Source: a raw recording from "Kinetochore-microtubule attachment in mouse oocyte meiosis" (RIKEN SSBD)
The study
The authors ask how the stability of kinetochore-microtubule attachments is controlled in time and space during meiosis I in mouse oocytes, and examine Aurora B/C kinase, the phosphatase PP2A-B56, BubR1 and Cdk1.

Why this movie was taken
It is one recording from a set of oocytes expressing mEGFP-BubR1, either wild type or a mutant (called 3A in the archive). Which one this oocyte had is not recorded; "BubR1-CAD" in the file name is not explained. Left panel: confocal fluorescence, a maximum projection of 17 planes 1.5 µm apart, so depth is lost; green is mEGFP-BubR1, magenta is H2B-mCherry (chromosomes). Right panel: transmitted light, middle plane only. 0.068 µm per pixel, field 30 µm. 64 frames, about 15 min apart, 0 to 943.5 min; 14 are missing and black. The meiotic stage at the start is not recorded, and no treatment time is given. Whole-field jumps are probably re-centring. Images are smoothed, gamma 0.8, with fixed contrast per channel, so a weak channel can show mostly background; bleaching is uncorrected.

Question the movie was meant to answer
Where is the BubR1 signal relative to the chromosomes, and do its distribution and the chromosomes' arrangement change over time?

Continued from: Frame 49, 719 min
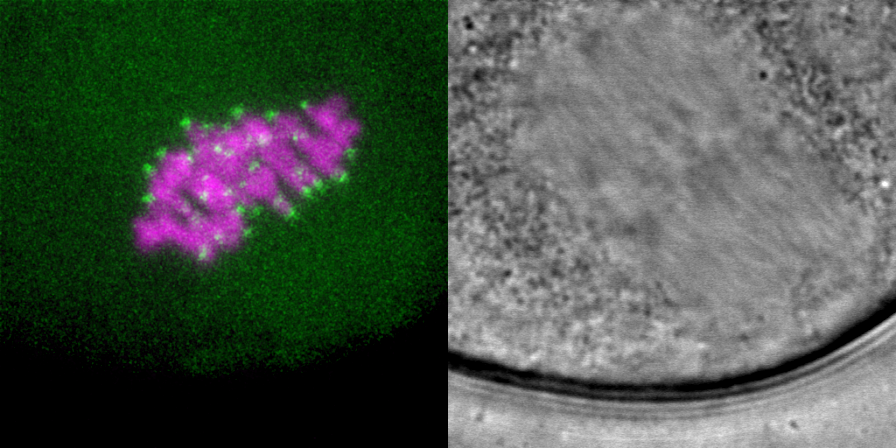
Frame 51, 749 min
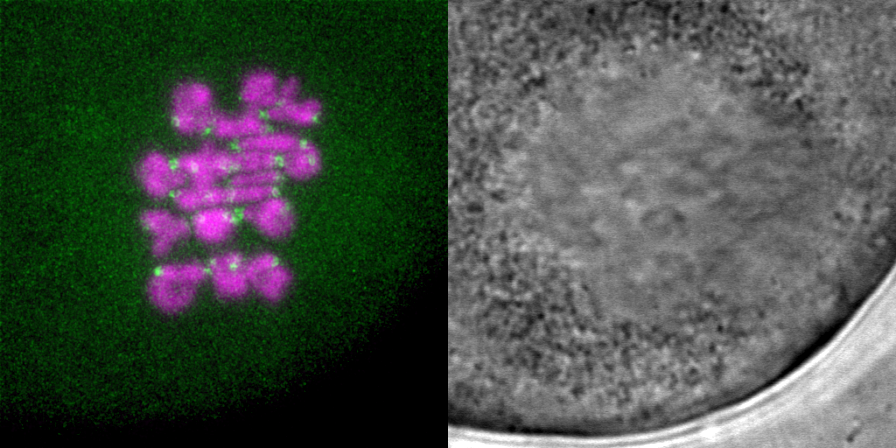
The homologues still have not separated about 11.2 hours after nuclear breakdown, but the even plate of 719 min now appears as a broader, looser array. The set goes from about 8 to 12 µm along the spindle axis, with little change across it. The gap isolating the lower three bodies runs roughly along this axis, so it parts neighbouring bivalents, not two sets of homologues.

Bivalent axes turn by roughly 40-50°, and the oocyte edge shifts in the same sense but less. The clear zone also looks rounder and its fibres less distinct, so the spindle has probably tilted out of the imaging plane, exposing bivalents that overlapped before. Real loss of alignment could contribute; the straightness at 719 min may therefore have been partly a matter of view.

Several central bivalents form thin, parallel bars with mEGFP-BubR1 at or near their ends, consistent with opposing pulls. Rounder marginal ones often carry it inward, with arms probably pushed outward. BubR1 thus persists without general loss; attachment stability remains unmeasured.

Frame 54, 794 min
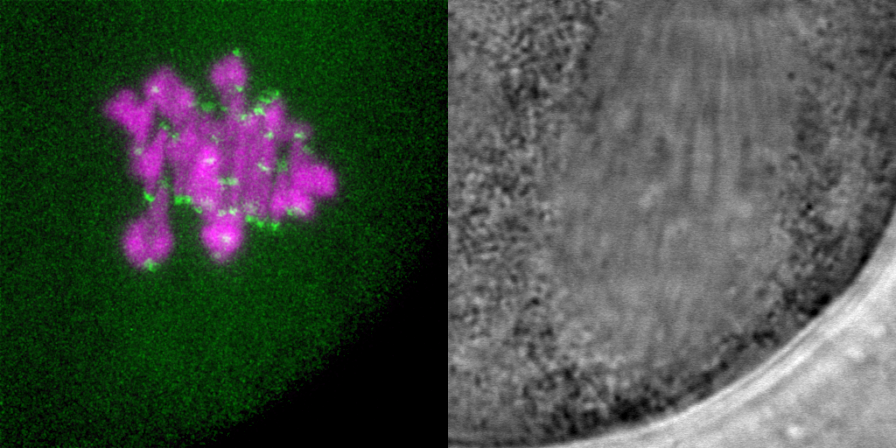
The homologues still have not separated about 12 hours after nuclear breakdown. The bivalents have regrouped into a denser central array, but some again sit toward the poles. Central bivalent axes turn steadily by roughly 80-90°, and the spindle fibres, sharp again from 779 min, end up nearly parallel to them. This supports my view that the spindle had tilted out of plane at 749 min. The oocyte edge turns the same way but much less, so tilting or rotation within the oocyte probably adds to rolling.

The array's outline turns less than its axes, so bivalents once at its ends now lie poleward of it. The lower left one draws out a neck toward the plate, with mEGFP-BubR1 at its outer tip and near the neck's other end, as if its homologues were pulled unequally. Alignment is therefore truly incomplete, not just loosened by viewing angle.

mEGFP-BubR1 still lines both poleward faces in rows, consistent with opposed homologous kinetochores, and shows no general loss; checkpoint activity and attachment stability remain unmeasured.

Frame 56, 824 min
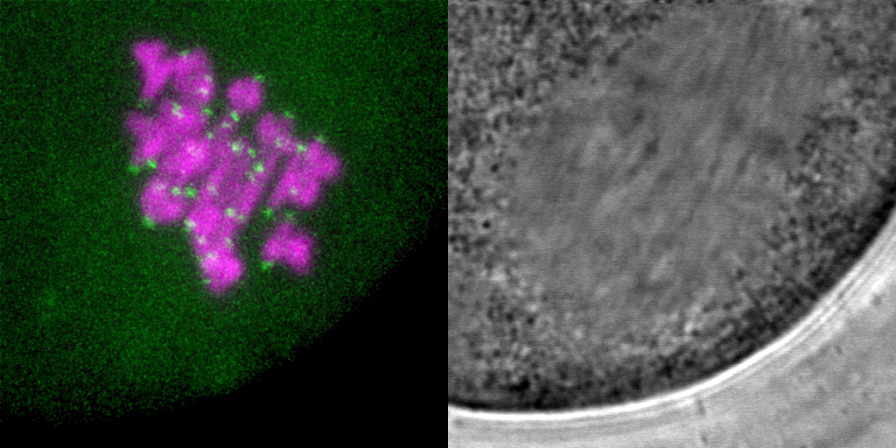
The homologues still have not separated about 12.6 hours after nuclear breakdown, and congression keeps gaining one bivalent while losing another. The necked lower-left bivalent moves back to the array, mostly by 809 min; its neck disappears by 824 min, while mEGFP-BubR1 stays at its outer tip and on its plate-facing side. This supports an unequal pull that has since become better balanced. Meanwhile a body appears separate at the right-hand lateral margin of the plate by 824 min. It probably left the adjoining group, although tilting could have exposed a hidden bivalent. Two others still protrude toward opposite poles.

Central bivalent axes and spindle fibres now swing back together by roughly 20-25°, and the oocyte edge shifts by a similar amount in the same sense, so rolling of the whole oocyte could explain this turn. BubR1 still marks both ends of the central bars, without general loss.

Three other oocytes recorded in this set separated their homologues roughly 5-8 hours after nuclear breakdown, so this one is clearly late. Incomplete alignment with an active checkpoint could explain the delay, but so could the expressed BubR1, or imaging stress to which this oocyte is more sensitive.

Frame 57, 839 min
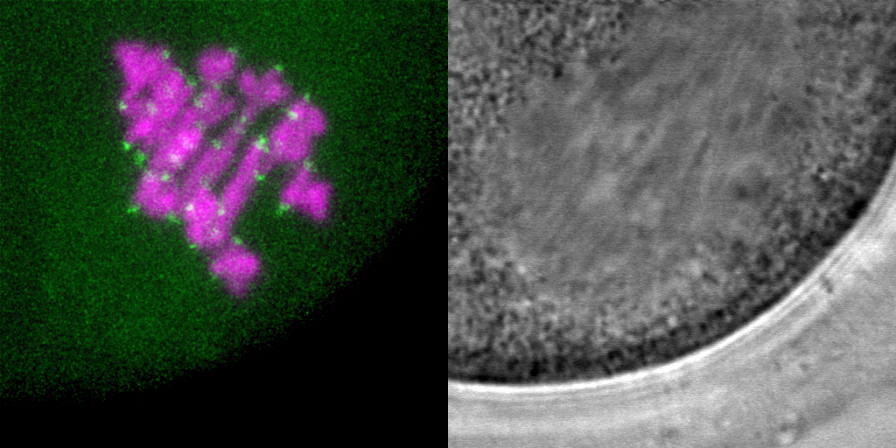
The homologues remain joined nearly 13 hours after nuclear breakdown, and congression is still uneven. Several central bivalents show as long parallel bars up to about 5 µm, divided by narrow gaps along the spindle fibres, with mEGFP-BubR1 at or near many of their ends. Opposing kinetochore pulls probably stretch them, though a slight tilt may also have exposed them more clearly. The gaps separate neighbouring bivalents, so they do not indicate anaphase.

Marginal bivalents behave differently. The lowest one is now almost detached from the array, mostly by a sideways shift, with a BubR1 focus facing the plate and its arms outward. The right-hand body moves up against the adjoining group but stays at the plate's lateral margin.

BubR1 persists on stretched and displaced bivalents alike. Continued correction of attachments is possible, but their stability is not measured.

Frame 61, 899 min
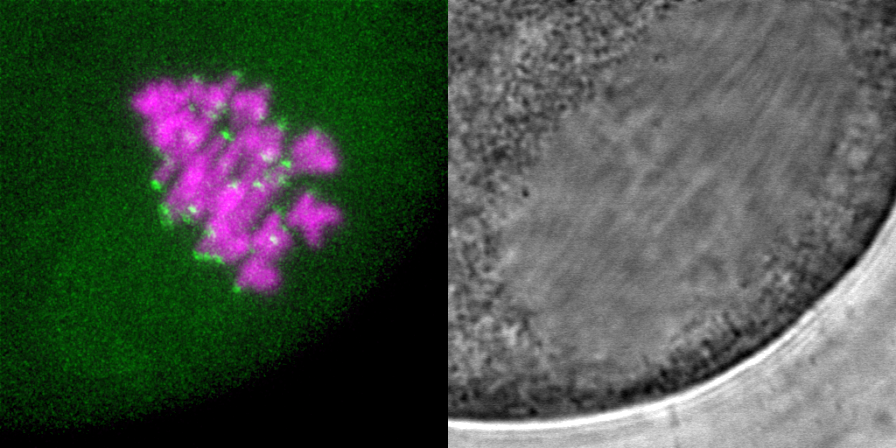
The homologues still have not separated nearly 14 hours after nuclear breakdown, and the central bivalents pack together while others stay outside. At 854 min the neighbouring bars look even longer and cleanly parallel, compatible with stretching between opposed kinetochores, although end-to-end overlap could lengthen them. By 899 min they lie closer and look shorter, and the set shrinks from about 19 to 17 µm in its longest dimension. Relaxation, tilting and overlap could each contribute.

A rounded bivalent breaks out of the right-hand group by 854 min, with mEGFP-BubR1 facing the plate, and by 899 min a detached body lies about 5 µm toward that pole. If it is the same bivalent, it is moving away from the equator. The marginal right-hand body stays outside, while the lowest body appears to regain contact.

BubR1 remains in rows on both poleward faces, including a bar about 2 µm long that could be adjacent or stretched kinetochores, and its foci keep their average brightness over this interval. It is faint on the right-hand outliers; a kinetochore hidden behind the chromatin or near the edge of the imaged depth could explain that, so it cannot be called release.

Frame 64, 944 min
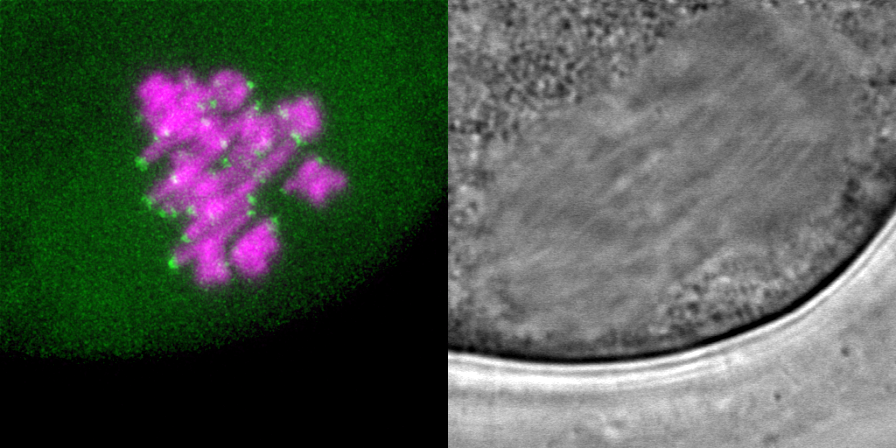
The homologues still have not separated when the recording ends, about 14.6 hours after nuclear breakdown. Central bivalents again appear as long parallel bars, so their compact look at 899 min was not lasting. One bar spans over 6 µm, probably a stretched bivalent or two overlapping end to end. Bivalent axes and spindle fibres turn together by roughly 15°, in the same sense as the oocyte edge, so whole-oocyte rolling could suffice.

Congression remains incomplete. One right-hand outlier now touches the array but still lies toward that pole, so contact need not mean alignment. The other stays detached and, against the turned axis, now lies poleward rather than marginal. A lower body separates slightly from its neighbour. Granular cytoplasm still divides part of the spindle from the cortex, but the chromosomes lie about 3 µm nearer the oocyte edge than at 794 min, so the spindle may be drifting slowly outward.

mEGFP-BubR1 lines both poleward faces, including the tip of a drawn-out bivalent, and shows clearly on the touching outlier, which argues against release there. In three other oocytes of this set the kinetochore foci weakened and were gone once homologues separated; here they keep roughly half their brightness at 300 min, in keeping with anaphase never starting. Persistent checkpoint signalling could explain the delay, but neither it, attachment stability nor BubR1 version is established.

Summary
In meiosis I, microtubules from opposite poles pull homologous kinetochores apart while chiasmata hold each bivalent together. Balanced pulls and pushing on the arms gather bivalents at the equator. This oocyte began in prophase I with mEGFP-BubR1 excluded from its nucleus. The nuclear barrier failed at about 60-75 min, admitting BubR1, though a remnant outline showed at 105 min. Chromosomes condensed, and BubR1 foci, almost certainly at kinetochores, appeared by 90 min. Until 285 min the bivalents exchanged neighbours, often with kinetochores inward and arms outward; a prometaphase belt was suggested but did not persist. By 300 min several had stretched along one axis, matching the spindle fibres, which indicates bi-orientation, while others scattered toward both poles, lengthening the set to about 28 µm. Congression followed: most outliers joined by 449 min and the last by 674 min. The plate looked straightest at 719 min, then loosened, partly through a changed viewing angle but also through real misalignment. The homologues had not separated by 944 min, about 14.6 hours after nuclear breakdown; three other oocytes of the set did so after roughly 5-8 hours.

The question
The movie partly answers it. The chromosomes go from dispersed bivalents (210 min) to a loose plate (494 min), then to an array of parallel bars with marginal bodies (749 and 944 min). mEGFP-BubR1 is a faint cytoplasmic haze at 0 min and sits at chromosome edges by 210 min, often facing inward. Later it lies mainly at opposite ends of aligned bivalents, lining both poleward faces, and remains on outliers too. Its position thus follows kinetochore orientation. Foci are brightest around 300 min, lose over a third of their brightness by 494 min as bivalents align, and end at about half, while the diffuse pool more than doubles. Alignment may therefore release some BubR1 but does not clear it; overlap and bleaching limit this reading. In the other three oocytes foci were gone once homologues separated. Attachment stability and checkpoint activity are unmeasured. Without the construct's identity, wild type and mutant cannot be compared.

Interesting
1. Congression is reversible, and anaphase never starts. Bivalents left the array after 719 min, and one outlier remained detached at 944 min. Correct attachments may be unstable, cohesion may be weakening, or the expressed BubR1 may sustain a checkpoint block; excess Bub3, its partner, blocks anaphase I in mouse oocytes even with aligned chromosomes (PMC2765619). I am fairly sure of the displacement, not its cause. Faster volumetric kinetochore tracking, cold-stable microtubule assays, Mad2 imaging and Mps1 inhibition could test this.

2. Long, thin central bivalents coexist with rounded marginal ones (749-944 min). Marginal bivalents may lack opposing pulls, although end-on views and overlap could create the contrast. Confidence is moderate. Three-dimensional inter-kinetochore distances combined with microtubule labelling would help; severing one kinetochore's fibre should shorten a stretched bivalent.

3. The spindle and bivalents turn together repeatedly after 554 min. Between 614 and 794 min the fibres sweep through roughly 225° in projection, while the nearest oocyte edge swings only about 100-140°. Whole-oocyte rolling contributes but probably does not account for all of it, although tilting out of plane limits the comparison. Labelled poles, actin and fixed zona landmarks would separate them, and actin perturbation could test whether actin drives any independent rotation.

